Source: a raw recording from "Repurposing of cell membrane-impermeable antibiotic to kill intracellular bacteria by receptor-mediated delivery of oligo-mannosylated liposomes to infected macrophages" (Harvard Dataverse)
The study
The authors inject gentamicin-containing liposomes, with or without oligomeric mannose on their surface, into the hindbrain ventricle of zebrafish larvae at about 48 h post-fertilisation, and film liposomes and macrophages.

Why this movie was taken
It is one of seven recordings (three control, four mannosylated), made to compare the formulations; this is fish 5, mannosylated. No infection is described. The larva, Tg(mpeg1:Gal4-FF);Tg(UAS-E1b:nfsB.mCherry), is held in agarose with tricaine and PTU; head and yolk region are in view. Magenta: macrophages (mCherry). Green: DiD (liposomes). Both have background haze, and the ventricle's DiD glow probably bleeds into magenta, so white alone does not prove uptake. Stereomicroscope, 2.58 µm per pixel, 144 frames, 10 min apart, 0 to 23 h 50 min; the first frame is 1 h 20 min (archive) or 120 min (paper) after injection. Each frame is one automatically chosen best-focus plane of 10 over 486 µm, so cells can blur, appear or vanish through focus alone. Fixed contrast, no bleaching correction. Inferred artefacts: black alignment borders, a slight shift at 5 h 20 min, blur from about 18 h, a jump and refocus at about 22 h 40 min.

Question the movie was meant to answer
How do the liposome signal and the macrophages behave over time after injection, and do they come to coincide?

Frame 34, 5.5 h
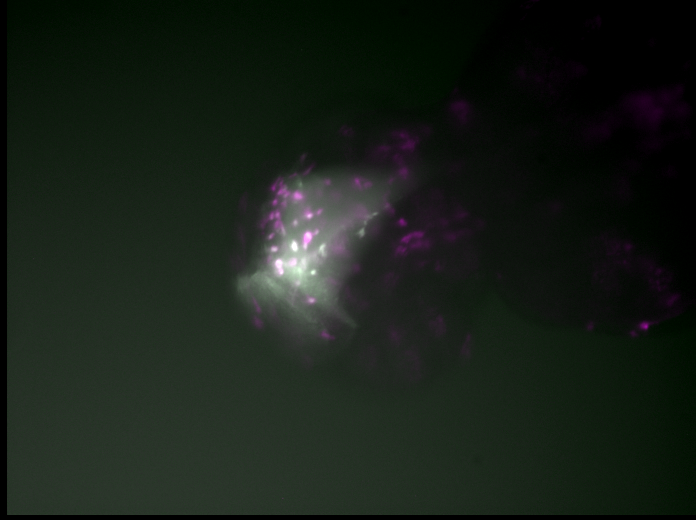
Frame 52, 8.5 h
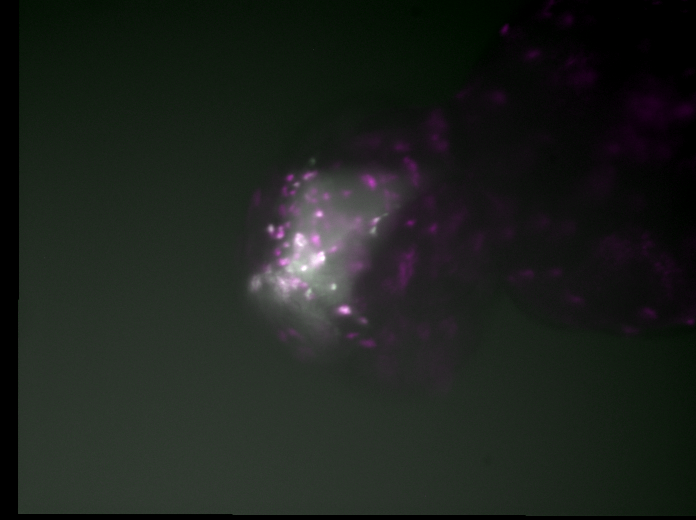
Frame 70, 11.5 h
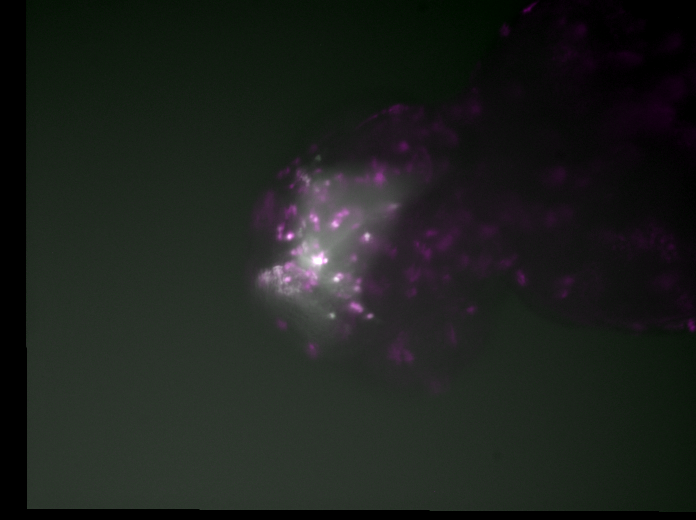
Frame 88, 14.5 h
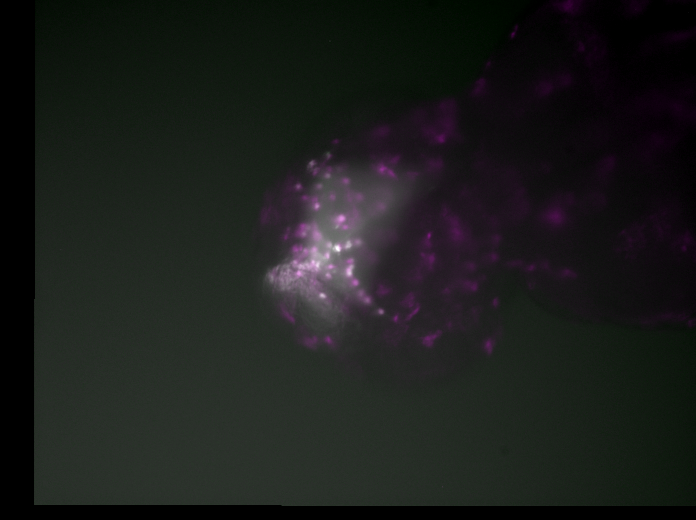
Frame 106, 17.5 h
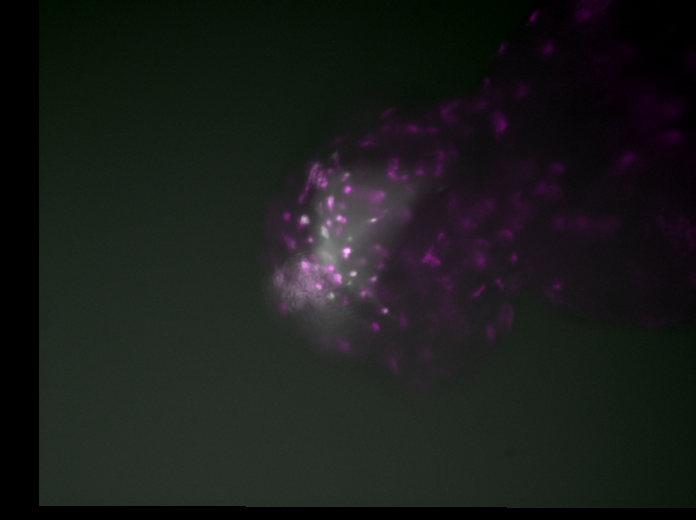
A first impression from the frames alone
A motile DiD carrier has no detectable mCherry. Seen: a compact DiD body travels about 100 µm outward between 8.7 and 9.5 h, then works about 60 µm back over 11.5 to 14.5 h, with no mCherry beyond bleed-through. Inference: reversal favours a crawling cell over fluid drift, so a phagocyte outside the labelled population may carry liposomes. Candidates are a neutrophil, a macrophage with patchily silenced Gal4/UAS expression (a known weakness of the system), or a detached brain cell. A clump pushed by an unseen cell is also possible.

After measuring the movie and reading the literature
Roaming liposome carrier without visible macrophage label
In one young zebrafish, a single bright clump of injected drug particles travelled about 100 micrometres out of the brain cavity's bright pool and crept back, with little or none of the red label that marks macrophages; whether a cell carried it was not shown.

Whether this was a cell is untested: no leukocyte marker, transmitted-light image or other focal plane is available. What follows rests on one body in one fish.

Liposomes injected into the hindbrain ventricle are expected to end in macrophages, which glow red in this line. One liposome-bright body travels with little or no red. From 8.7 to 9.5 h it runs nearly straight for about 105 µm out of the bright pool, in steps of 13 to 33 µm per 10 min. It works back about 109 µm between 10.2 and 14.5 h (the reader's 60 µm is the part after 11.5 h), then stays within a few micrometres for over three hours. Tissue drift was removed and is too small to make the outward run; a neighbouring spot stays separate. Frames are single chosen planes, so hidden neighbours are possible, but a smooth run is unlikely to come from plane choice.

The red at the body is close to DiD bleed-through. After subtraction 1.2 ± 2.9 grey levels remain, against -0.6 for a stationary clump and a median of 15 for other red peaks; the same measure gives 16-19 when a macrophage touches the body. Against a complete absence, the residue depends on the bleed-through fraction used, weak red peaks sit at the body in 5 of 37 frames, and a macrophage dimmer than about a third of the median would be missed.

The cause is inference. At f55-57 no visible macrophage is closer than 34 µm, and its steps do not follow those of the nearest red cell; contact just before and after that run is possible. Reversal and parking argue against free drift. But none of the other 7 DiD-only tracks in this fish moved more than 26 µm, so such bodies are usually passive, and a loose clump moved by something unseen is a serious rival. A phagocyte with little or no mCherry is the best single reading, slightly under even odds; neutrophil and dim macrophage cannot be told apart.

DiD-only bodies occur in 5 of 5 other movies; a move of at least 50 µm was confirmed by eye in 1 of 5 (mannosylated fish 6), and the long two-way trip in 0 of 5. Control candidates are ambiguous, so no effect of mannose is claimed.

The record does not mention this; the paper could not be opened. The nearest paper shows neutrophils as well as macrophages engulfing inert beads, using the same macrophage reporter, so the event would be an example of a known kind. What remains is a caution: overlap with mCherry alone could miss some uptake.

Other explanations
1. Loose clump moved by a cell too dim to see, or sliding on the wall with tissue growth or slow fluid movement: about 0.27. Fits the 7 passive tracks in this fish and many in controls. Against: reversal, and the stationary clump nearby shifts only a few micrometres.
2. Loose clump pushed or dragged by a visible mCherry macrophage: about 0.12. Step correlation with the nearest red peak is r=0.17 (x), -0.02 (y) over 27 of 35 intervals. But a red peak lay 4.5 px away at f54 and 1.4-5.1 px away at f58-59 and f73-76, so contact at the start and end of the run is possible, and an out-of-plane macrophage would be missed.
3. Free fluid drift alone: about 0.05. It should not creep straight, reverse and then park for 3 h (inference; flow not measured).
4. Non-leukocyte (mannose-receptor brain lymphatic endothelial cell, detached or dying brain cell): about 0.07. The lymphatic cells appear from about 56 hpf along the mesencephalic vein, a poor match for location.
5. Two spots joined, drift or focus artefact: about 0.04. The second DiD spot is separately visible and drift is too small. Frames are single chosen planes, not projections or averages; plane switching can hide neighbours or alter brightness but is unlikely to produce a smooth 105 µm sideways run. The body looks sharp in both channels, which argues against different focus between them.

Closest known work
Nearest, PMC6746390 (opened at passages): in 2-3 dpf zebrafish, inert beads were phagocytosed by both neutrophils and macrophages, and macrophages engulfed bead-laden neutrophils; figures use this mpeg1:Gal4FF x UAS-E1b:NfsB-mCherry reporter with mpx:EGFP. Same: particles can sit in mCherry-negative phagocytes. Differs: somite injection, beads or spores, neutrophils labelled. Left as new: one possible liposome example in the hindbrain ventricle, with the carrier unidentified.

PMC4992281 (opened at passages): neutrophils are the main early arrivals after hindbrain-ventricle injection at 2 dpf, but with pneumococci.

PMC4596833 (opened at passages): mpeg1-driven fluorescence can fall below detection in living macrophages, but under mycobacterial infection.

PMC5457137 (opened at passages): brain lymphatic endothelial cells take up tracer from the ventricle, and their uptake is blocked by mannose-receptor ligands; different position and tracer.

PMC7371701 (abstract only): intravenous liposomes taken up by endothelium and macrophages.

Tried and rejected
Joined spots rejected: smooth track, second spot separately visible. Stage or tissue drift rejected. Saturation rejected. Escort by a visible macrophage not supported, but not excluded at the start and end of the run. Backward tracking failed before f58 and was replaced by guided peaks. Cross-movie linking broke the known track into pieces (59 and 23 µm), so its counts are lower bounds. Fish 3 border hits rejected as artefacts. Not run: leukocyte marker, transmitted light, other focal planes (not in the supplied data). Searches on reporter silencing and fluid flow gave no decisive paper.

